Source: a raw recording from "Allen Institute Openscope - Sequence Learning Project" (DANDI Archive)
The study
Head-fixed mice on a running wheel passively watch three 2 s natural movie clips (A, B, C) while two-photon imaging covers four visual cortical areas at two depths each. It asks whether neurons come to predict a learned sequence, and whether this is common to several areas.

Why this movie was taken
It is one of many recordings, not chosen for its content. Awake female mouse 686385 (Cux2-CreERT2;Camk2a-tTA;Ai93, GCaMP6f in upper-layer excitatory neurons, brighter when a cell fires), area PM, 175 µm deep, 64 min into a training session, after 500 A-B-C repeats; three earlier training sessions. Left: fluorescence. Right: dF/F against each pixel's median in this clip, 0 to +66%, more smoothed; flickering speckle is noise. 142 frames, about 0.42 s apart (4 raw frames averaged), 0 to 59.26 s; 1.21 µm per pixel. Motion-corrected, cropped, shrunk. Random order, onsets (s): A -1.2, B 0.8, C 2.8, B 4.8, B 6.8, grey 8.8, B 10.8, grey 12.8, A 14.8, grey 16.8, C 18.8, C 20.8, grey 22.8, B 24.8, A 26.8, grey 28.8, C 30.8, B 32.8, grey 34.8, A 36.8, B 38.8, grey 40.8, grey 42.8, A 44.8, A 46.8, grey 48.8, B 50.8, C 52.8, C 54.8, B 56.9, A 58.9. Running (cm/s, 3 s means): 53 42 49 47 32 0 0 30 35 41 20 12 0 0 0 0 1 3 5 1. Averaging hides fast timing; cells active most of the time may show little dF/F.

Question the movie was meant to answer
Which cells in this field change brightness, when, and does this bear any relation to the clips, the grey screen or running?

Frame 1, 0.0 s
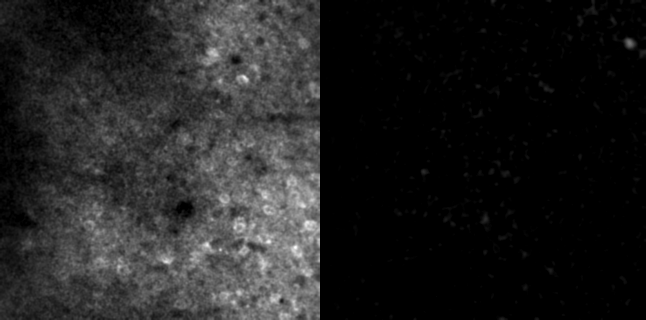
These are upper-layer excitatory neurons of area PM, a higher visual area that receives input from primary visual cortex and, in other mouse work, is also influenced by running and arousal. Spikes open voltage-gated calcium channels, and the calcium entering the cell brightens GCaMP6f within tens of milliseconds, then fades over several hundred. One averaged frame therefore reports a recent burst, not single spikes. GCaMP6f stays in the cytoplasm, so many somata appear as rings around unlabelled nuclei, set in a haze of dendrites and axons (neuropil). The dark round gaps and the dark streaks are probably blood vessels, and the dim flank of the field may lie under a larger vessel or be labelled less well.

The experiment asks whether these cells follow clip content, sequence expectation, grey screen or locomotion. Random order here removes the learned A-B-C predictability.

The mouse is running fast, about 1.2 s into clip A, yet the population is mostly near its baseline: only one soma, near the field's edge in the well-labelled region, stands clearly above its own median. Bright rings without dF/F may be cells with high expression or steady calcium. Whether the active soma is answering clip A, running or neither cannot be told from one moment.

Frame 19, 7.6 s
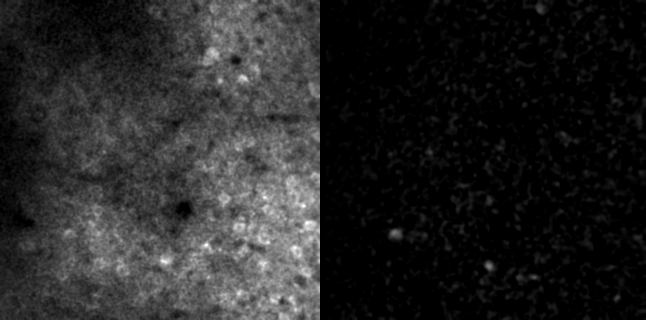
A few PM neurons fire in brief, separate bursts, and different cells take part each time. The soma active at the start is back near baseline by 0.8 s, consistent with a short burst followed by calcium clearance. The clearest group is a mid-field pair that fires late in clip C: one soma rises at 4.2 s, 1.4 s into C, and its neighbour peaks at 4.6 s, 1.8 s into C. At 5.0 s, 0.2 s into B, the pair is still bright and a few weaker cells and small spots join it, perhaps dendrites cut in cross-section. All are back near baseline by 5.9 s. A soma at the upper edge then flares alone at 5.9 s, 1.1 s into B. At 7.6 s, 0.8 s into the repeat of B, two other somata in the lower half of the field are active.

The mouse runs fast throughout, so running alone does not explain these switches, although it may set overall excitability. The pair started before B appeared, so late-C images are a likelier drive than the clip change, and spontaneous firing remains possible. Only the weaker cells that join at 5.0 s could be answering the change of clip. One showing of each clip phase does not yet test whether any response repeats.

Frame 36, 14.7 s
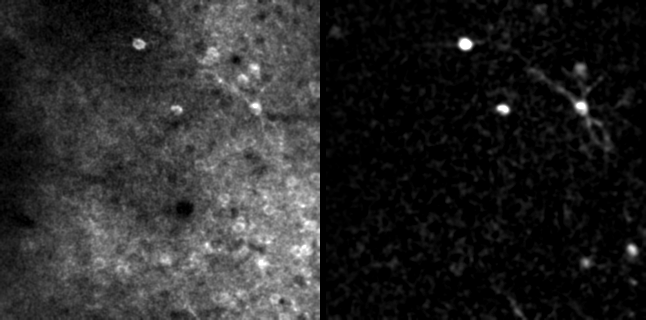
Three neurons fire together in both grey intervals, led by the large neuron beside the upper vessel gap. It is already active at 8.8 s, about when the first grey starts, and by 9.2 s its burst lights long dendrites that radiate across the upper field, probably through back-propagating spikes. Its soma stays bright to 10.9 s, just after B begins, is near baseline by 12.2 s, and fires again from 13.0 s, 0.2 s into the second grey. An elongated neuron in the lower half and a weaker cell near the dim corner are active with it both times. Both greys follow B, but the vessel-gap neuron stayed silent when B gave way to C at 2.8 s and to another B at 6.8 s. The end of B alone is therefore not enough, and grey or the luminance change fits better; two matches could still be chance.

The upper-edge soma seen 1.1 s into B fires again at 8.0 s, 1.2 s into the repeat, and weakly at 11.8 s, 1.0 s into the next B, so mid-B images probably drive it.

Late in the second grey other neurons take over. A mid-field soma fires at 14.3 s, and at 14.7 s one cell fills its soma and several dendrites with calcium. The clip A onset falls at this frame's edge, and the mouse, running at both greys, soon stops, so slowing is another possible cause.

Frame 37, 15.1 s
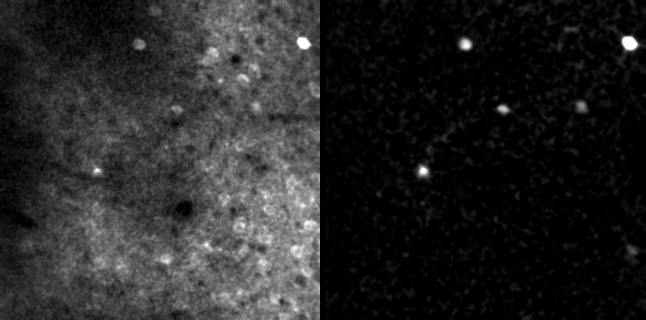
Activity passes from one small set of PM neurons to another within about 0.4 s, as grey gives way to clip A. The neuron that had filled its dendrites has probably stopped bursting: its branches are lost in the noise and its soma falls by about half. Dendrites probably drop out first because their signal was weaker and because thin processes, with much membrane per volume, clear calcium quickly. Two other somata from the 14.7 s group dim but stay well above baseline, as expected if firing has stopped or slowed while calcium is still being removed.

Meanwhile a soma at the field's edge becomes the brightest cell, at least doubling its fluorescence, and a smaller soma brightens on the opposite side of the field. The edge soma occupies the same place as the one that was fading 1.2 s into clip A at the start, and it has been quiet in between through B, C and grey, so it is probably the same neuron answering A again. It appears about 0.3 s after clip A onset, a plausible visual latency. The mouse also stops running at about this time, so a locomotor change is not excluded for this showing, but it was running fast when the cell was active in the first A.

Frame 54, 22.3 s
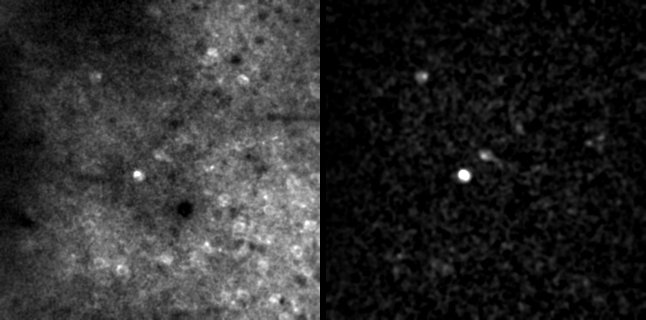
PM neurons keep firing in turns while the mouse stands still, so this activity does not need running. The edge soma that was brightest just after clip A onset is at baseline by 16.4 s, late in the clip, when almost the whole field is quiet.

In grey, the mid-field soma that had fired late in the previous grey and faded in A fires again from 17.2 s, 0.4 s in, and holds a plateau to 18.5 s before fading early in clip C. A plateau that long needs continued spiking. A weaker cell in the lower field stays raised over the same period. This is a different cell from the large neuron beside the upper vessel gap, which stays silent throughout this grey, so neurons active in grey do not all respond to the same grey.

One soma of the late-C pair becomes the brightest cell at 20.2 s, 1.4 s into the first C, and again at 22.3 s, 1.5 s into the repeat. Its calcium falls to a low level between the two peaks, so it fired anew each time. The same phase also preceded its activity at 4.2 s, which points to a stretch of C as the drive. Its neighbour joins weakly at 22.3 s but not in the first C, so the two share this preference with different reliability. The first response came while the mouse stood still, so arousal is not needed.

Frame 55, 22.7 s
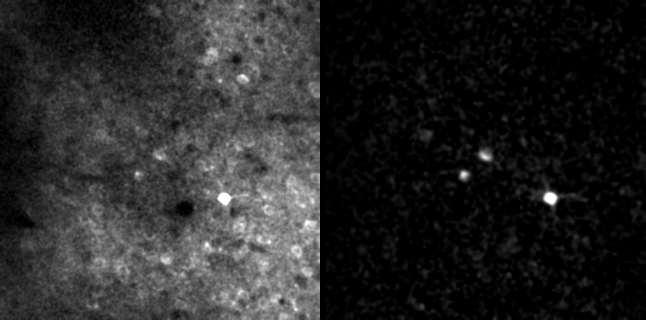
A PM neuron beside the large vessel gap fires a strong burst as clip C is ending, going from no clear signal at 22.3 s to the brightest cell in the field within one frame. Calcium also lights several short processes around its soma, probably proximal dendrites invaded by back-propagating spikes, as in the 14.7 s burst. The same soma had brightened weakly at 20.6 to 21.0 s, around the end of the first C, so the last images of C may drive it, with very different strength on the two showings.

The late-C soma that led at 22.3 s has dimmed sharply but remains above its median, as expected if it has stopped or slowed its firing while calcium is cleared. Its neighbour holds its somatic signal or gains slightly, so it is probably still spiking, although its process has faded into the noise. A third soma, toward the dim corner, has dropped almost to baseline.

Grey begins only at this frame's edge, too late to be a likely trigger given visual latency. The return to running may have added gain, and spontaneous firing remains possible. The staggered peaks argue against one shared, synchronous drive and fit cells that each answer a slightly different moment of the clip.

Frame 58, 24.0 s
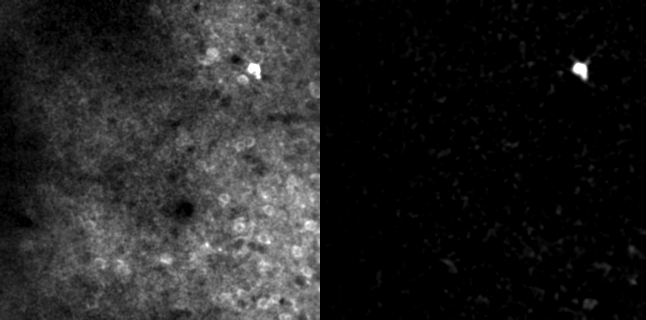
The large PM neuron beside the upper vessel gap takes over as the clip gives way to grey, and keeps firing. It shows no clear signal at 22.7 s, but by 23.1 s, about 0.3 s after grey onset, its soma and several radiating dendrites are full of calcium. The branches fade at 23.5 s while the soma stays high, and the soma is brighter still at 24.0 s, 1.2 s into grey. Clearance alone cannot hold or raise calcium, so it is probably still spiking.

It sits exactly where the neuron active in the first two greys sat. It has now fired in grey after B, B and C, which favours grey or clip offset over any one clip's ending. It was silent, however, in the grey that followed A at 16.8 s, when the mouse stood still, whereas the mouse was running in all three greys that drove it. Running, or what came before, may therefore gate its response.

The cells active late in C fall silent: the pair is nearly gone by 23.1 s, and the bursting cell by the large vessel gap is still bright then and fades to baseline by 24.0 s. Loss of visual drive could explain this, but so could bursts ending by themselves.

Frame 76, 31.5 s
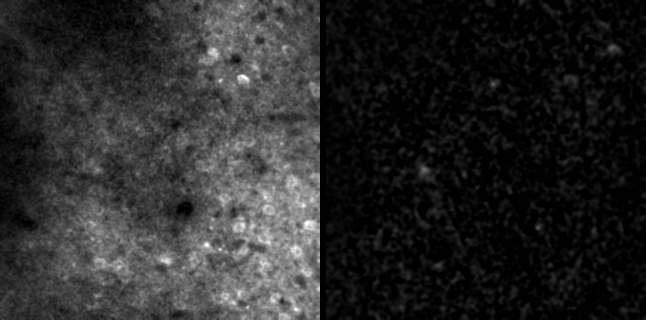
The PM neuron beside the upper vessel gap carries its burst across the end of grey. In late grey, at 24.4 s, the mid-field grey neuron and several weaker cells join it. Its soma is still bright at 25.2 s, 0.4 s into clip B, because it was either still spiking or clearing a strong load of calcium, and it is near baseline by 26.0 s.

The edge soma then fires as clip A starts: it is bright at 26.9 s, peaks at 27.3 s, is fading at 27.7 s and is near baseline by 28.2 s. This is the third clip A in which it has been active, and the mouse is running fast this time, so the response needs neither standing still nor the slowing seen at 15.1 s. A soma cut by the upper border fires as A ends, at 28.6 to 29.0 s, as it did at the ends of A at 0.8 and 16.8 s.

When grey returns at 28.8 s the vessel-gap neuron stays silent throughout, although the mouse is running, so neither grey nor running drives it reliably. The mid-field grey neuron does fire, late in this grey at 30.7 s, and fades in C. At 31.5 s, 0.7 s into C, only weak signals remain. The population is otherwise quiet while the mouse runs, so running is not sufficient to raise activity here.

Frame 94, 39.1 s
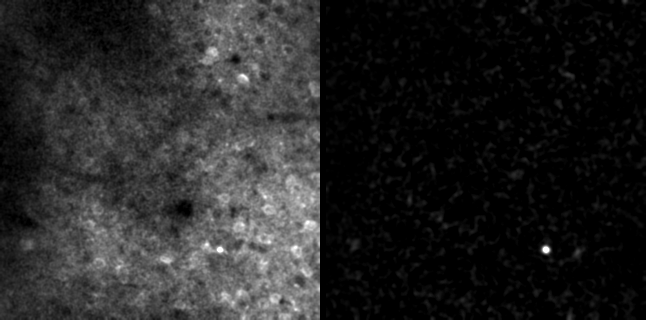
PM cells take turns at particular moments of the clips as the mouse slows to a stop, and a small group forms late in grey. The mid-field late-C pair fires again, peaking at 32.4 s, 1.6 s into C, and decaying as B begins, so C rather than B drives it. The upper-edge soma then fires alone at 33.6 and 34.0 s, 0.8 to 1.2 s into B, as in most earlier showings of B. Its rise is roughly twice as large as when the mouse ran fast, so running may reduce this response; in other recordings activity in PM often falls as running speed rises [PMC8967903].

The mid-field grey neuron fires weakly at 36.1 s. At 36.6 s, 1.8 s into grey, about five other separated cells are active together. One lies beside the upper vessel gap, but on the opposite side from the large grey-active neuron, which stays silent. With no new images, and the mouse just stopping, this grouping may be spontaneous or state-related.

The edge soma then answers clip A at 37.0 and 37.4 s, beginning about 0.2 s after onset, now with the mouse still, and has faded by 37.8 s. The border soma fires at 38.7 s as A ends. At 39.1 s, 0.3 s into B, a compact, filled structure flares on a small spot visible at rest. It lacks a nuclear gap, so it is probably a thick dendrite crossing the plane, though a soma cap is possible.

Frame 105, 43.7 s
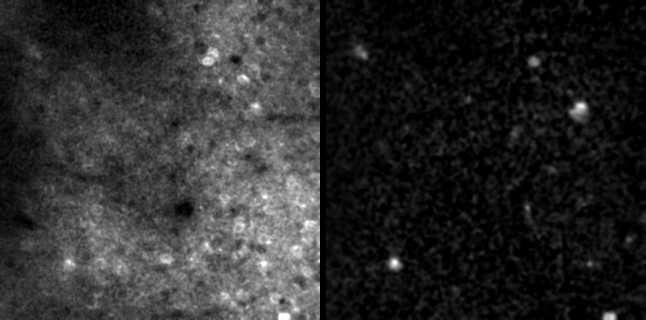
PM neurons follow clip B, then the grey screen, and late in a long grey a group seen before reassembles while the mouse stays still. In clip B, the compact structure holds its signal to 39.5 s and then decays, as calcium clearance would produce, while the upper-edge soma fires strongly at 39.5 and 39.9 s, its usual phase of B. Both are near baseline by 40.8 s, as B ends.

In the first grey, the mid-field grey neuron rises from 41.2 s, peaks at 41.6 s and sags by 42.4 s. It peaks again at 42.9 s, near the start of the second grey period, before fading by 43.7 s. Two peaks imply two bouts of spiking, and the first began within about 0.8 s of grey onset. The large neuron beside the upper vessel gap stays silent through both periods.

At 43.3 s a neuron with several lit dendrites bursts, the same one that did so at 14.7 s. By 43.7 s, 2.9 s into continuous grey, about six widely separated somata are active, and the surrounding neuropil is a few percent brighter. Four of them, including the soma on the far side of the upper vessel gap, were also active together at 36.6 s and rarely otherwise. With no new images in either case and stopping no longer recent, this looks like a recurring ensemble, probably internally generated; grey itself could still favour it.

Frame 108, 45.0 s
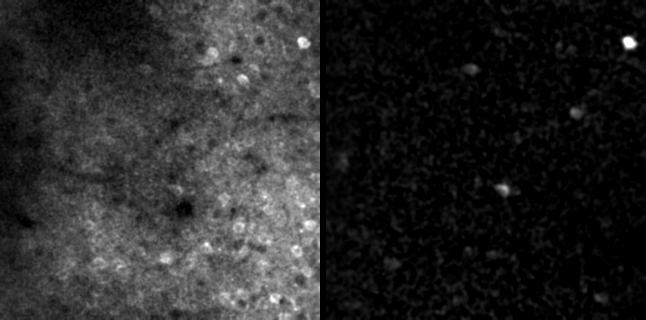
The late-grey group in PM breaks up cell by cell while the mouse stays still, and the edge neuron fires strongly as clip A begins. The soma on the far side of the upper vessel gap holds its calcium through 44.1 s but is nearly lost by 44.6 s. The neuron that had lit its dendrites drops steeply at 44.1 s and is at baseline by 44.6 s, while a dimmer soma just beside it, another member of the 36.6 s group, stays raised until 45.0 s. A mid-field soma flares at 44.1 s and decays as calcium is cleared. These staggered time courses suggest overlapping individual bursts rather than one unified event.

A soma beside the large vessel gap rises by 44.6 s, before A starts, so A cannot have triggered it. By contrast, the edge soma goes from no clear signal at 44.6 s to the brightest cell at 45.0 s, about 0.2 s after A onset. It lies in the same place as the soma that fired early in A at 15.1, 26.9 and 37.0 s and has been quiet outside A, so this is very probably one neuron driven by the opening images of A. The clip has now followed grey and B, with the mouse running and still, so neither the preceding stimulus nor running explains it.

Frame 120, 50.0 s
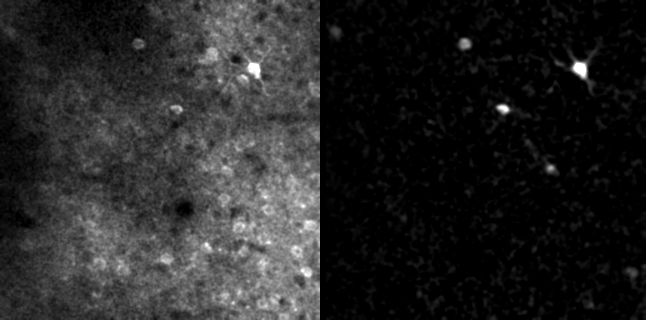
The PM neuron at the field's edge fires in both back-to-back showings of clip A. Its calcium stays high at 45.4 s, is mostly cleared by 45.8 s and gone by 46.7 s at the end of the first A. It is high again at 47.1 s, 0.3 s into the repeat, and near baseline by 48.3 s. A fall to baseline followed by a new rise requires renewed spiking, so early A content or A onset drives it, without running and without a need for a different clip beforehand. A smaller soma on the opposite side of the field, active in A at 15.1 s, fires beside it at 47.1 and 47.9 s. The end of A has its own cells: the border soma and a soma in the lower field fire at both endings, around 46.7 and 48.8 s.

Activity then builds through grey. The mid-field grey neuron rises at 49.2 s, 0.4 s in, and strengthens by 50.0 s, when the large neuron beside the upper vessel gap bursts strongly enough to light its dendrites. A rounded soma in the dim region and a cell with a faint process join them. The mouse is almost still and the grey follows A, so the vessel-gap neuron needs neither running nor a particular preceding clip, although it failed in the four greys before this. The mid-field soma is the more dependable grey cell.

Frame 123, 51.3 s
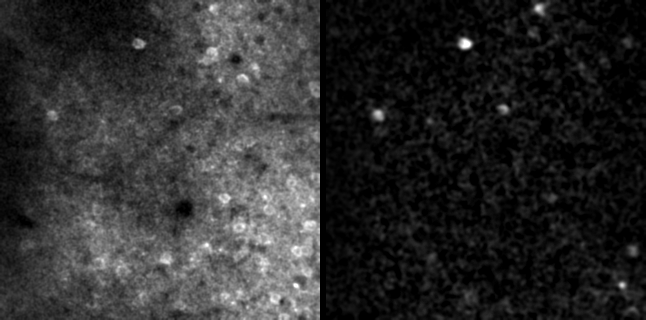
PM activity passes from the grey-period neurons to a different set about 0.5 s into clip B. The neuron beside the upper vessel gap has probably stopped bursting: its dendrites are lost by 50.4 s, still in grey, and its soma fades to near baseline by 51.3 s. Its decline starts before B, so B cannot have ended the burst. The mid-field grey neuron instead stays bright through 50.9 s, implying continued spiking, then drops at 51.3 s, when new visual input could be suppressing it; it has faded in this way early in the clip after most earlier greys.

The rounded soma in the dim region loses its signal by 50.4 s and is the brightest cell at 51.3 s, so it has fired again. A second soma on the dim flank joins it, and the upper-edge soma begins its response to B, at a plausible visual latency. The weak signal across the field also rises by several percent. Resting cells keep their positions and contrast, so this is probably neuropil driven by B rather than movement. One showing cannot establish a B preference for the two dim-region cells, which did not fire at this phase of earlier B clips.

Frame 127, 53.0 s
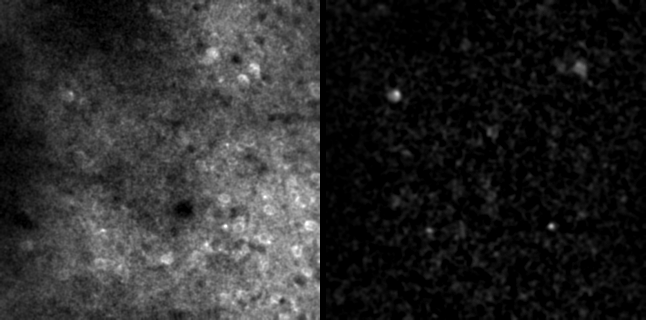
The PM neuron at the upper edge of the field fires strongly in mid-clip B while the cells active earlier in B fall silent. Its soma goes from moderate at 51.3 s to by far the brightest cell at 51.7 and 52.1 s, 0.9 to 1.3 s into B. This implies sustained spiking; it then drops steeply at 52.5 s and is near baseline by 53.0 s. It has now fired about 0.7 to 1.3 s into seven of eight showings of B, missing only the first, so a particular stretch of B drives it. Its rises were smaller at 5.9, 8.0, 11.8 and 25.6 s, with the mouse running fast, than at 34.0, 39.9 and 51.7 s, with the mouse slow or still. Running therefore probably lowers its gain and does not set its timing.

The rounded soma in the dim region fades over about 1.5 s, as slow calcium clearance or dwindling firing would produce.

At 53.0 s, 0.2 s into C, a different soma on the dim flank brightens for a single frame. It did the same as B gave way to C at 2.9 s, to grey at 8.8 and 13.0 s, and to A at 26.9 s, so the last images of B are its likely drive, although it skipped some endings. The neuron beside the upper vessel gap also rises weakly here, outside grey.

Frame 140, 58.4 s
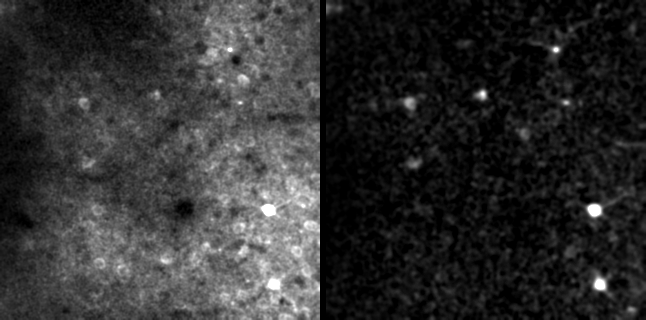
Two neighbouring PM neurons in mid-field fire late in both back-to-back showings of clip C, as in earlier showings. One peaks at 54.2 s, 1.4 s into C, and its neighbour at 54.6 s. Both are at or near baseline by 55.5 s, and both fire again at 56.3 s, 1.5 s into the repeat, before fading in B. The first soma has now responded late in all six showings of C and the second in five of six, with the mouse running fast, still or nearly still, so late-C images drive them and running is not needed. Their order shifts between showings, which suggests that the two are not locked to exactly the same moment.

The upper-edge soma fires at 57.6 and 58.0 s, 0.7 to 1.1 s into B, and is near baseline by 58.4 s, repeating its mid-B response.

At 58.4 s, late in B, two other somata burst intensely, one lighting a dendrite, with several weaker cells. The previous B lacked this at a similar phase, so arousal or spontaneous firing is plausible. The neuropil is several percent brighter, while resting cells stay in place and keep their contrast, so this is probably a real rise in network activity rather than an effect of movement.

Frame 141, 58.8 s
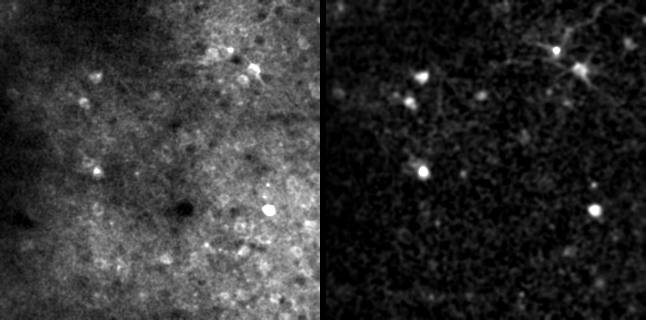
PM activity broadens as clip B ends, and the large neuron beside the upper vessel gap fires hard enough to fill several radiating dendrites with calcium. It showed no clear signal at 58.4 s, and grey is absent here, so its grey preference is at most partial. Clip A begins at about the time this averaged frame does, so the first answers to A may already be included: the edge neuron shows a faint rise, as does the smaller soma on the opposite side that has fired in several A clips, here already strongly.

Across the gap, a compact spot that was lit at 58.4 s brightens further along with thin branches, which fits a thick dendrite of another cell dividing near this plane. Another soma toward the dim flank also rises sharply, while its neighbour strengthens.

One of the two intense bursters holds its calcium, so it is probably still spiking, but its dendrite is lost. The other falls at least threefold within 0.4 s, about as fast as the edge neuron fades after its responses, so ordinary clearance after its spiking stopped is enough. Resting cells keep their positions to within half a micron and keep their contrast, so movement probably adds little to this turnover. Arousal-related firing remains plausible; the mouse is barely running.

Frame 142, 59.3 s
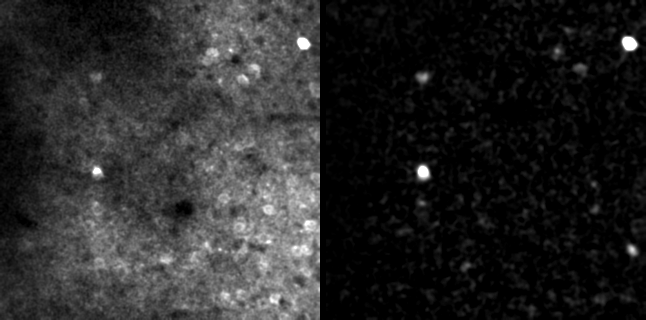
The broad late-B activity in PM collapses within about 0.4 s as clip A begins, while the neuron at the field's edge fires strongly. Its soma is faint at 58.8 s and the brightest cell at 59.3 s, about 0.4 s after A onset, with calcium also in a short dendrite. It has now fired within about half a second of all six A onsets in the recording, after grey, B and A, with the mouse running and still, and was fading from the A under way at the start. It was quiet everywhere else, so its visual drive by early A is the firmest result here.

The neuron beside the upper vessel gap has probably stopped bursting: its dendrites are lost and its soma is near baseline, as the compact spot across the gap nearly is. The remaining intense burster also falls steeply, and the neuropil returns to its usual level, so network activity as a whole has dropped. One soma toward the dim flank stays bright; it is the smaller cell that has fired in several A clips, so A may be sustaining it, while its neighbours fade. Another edge soma brightens lower down. It fired in several greys before, so this rise need not belong to A.

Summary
Upper-layer excitatory neurons in PM convert bursts of spikes into calcium, which GCaMP6f reports while the cell fires and until calcium is cleared. The population stayed sparse: usually one to five somata rose above baseline, and different cells took over within 0.4 to 1 s. Many of these turns were tied to a clip phase. An edge neuron fired just after all six A onsets (15.1, 26.9, 37.0, 45.0, 47.1, 59.3 s) and was fading from an earlier A at 0.0 s. A border soma fired at the end of each A, an upper-edge soma in the middle of eight of nine B clips, and a mid-field soma late in all six C clips, with its neighbour in five. Another mid-field neuron fired in eight of nine greys, often late. The large neuron beside the upper vessel gap fired in only four greys (8.8, 12.8, 22.8, 48.8 s), sometimes filling its dendrites. Groups formed late in grey (36.6, 43.7 s), and broad activity at 58.4 to 58.8 s had mostly collapsed by 59.3 s.

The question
Largely answered for a few cells. The early-A, late-A, mid-B and late-C neurons follow clip content or onset, with repeats far beyond what shuffled clip labels give. In a recording of the same field three days earlier, with A, B and C in fixed order, the edge neuron's position was active in all ten A clips and the late-C position in all nine C clips. The mid-field neuron and a weak cell near the dim corner follow grey. The vessel-gap neuron does so unreliably, and it also fires late in B at 58.8 s. Running is neither necessary nor sufficient, since clip-locked cells respond both running and still. The mid-B cell, however, rose 23 to 53% while the mouse ran fast and 59 to 95% when it was slow or still. Sequence prediction is not tested, and most other cells fired too seldom to assign.

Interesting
1. Four separated neurons became active together late in two greys (36.6, 43.7 to 44.1 s) and hardly otherwise. This could be a spontaneously recurring ensemble, as described in mouse visual cortex [PMC8376248], a response to prolonged grey, or reactivation of some clip-driven pattern. I am fairly sure of the grouping, though the cells were picked after the fact, and unsure of its cause. Compare membership across many greys of different length with shuffled data, while tracking pupil size.

2. The mid-B neuron keeps its timing while its size varies, and fast running goes with smaller responses. In other recordings PM activity often falls with running speed [PMC8967903]. Time in the session is an alternative, because most running came early. I am moderately sure. Many B showings sorted by speed and session time would separate these.

3. Strong bursts light dendrites that drop out within about 0.4 s, while somata stay bright longer (9.2, 14.7 to 15.1, 43.3, 50.0 to 50.4 s). Back-propagating spikes with faster dendritic clearance, or simply weaker dendritic signal, could explain this. I am fairly sure of the pattern. Fast imaging of soma and branches in sparsely labelled cells would separate the two.

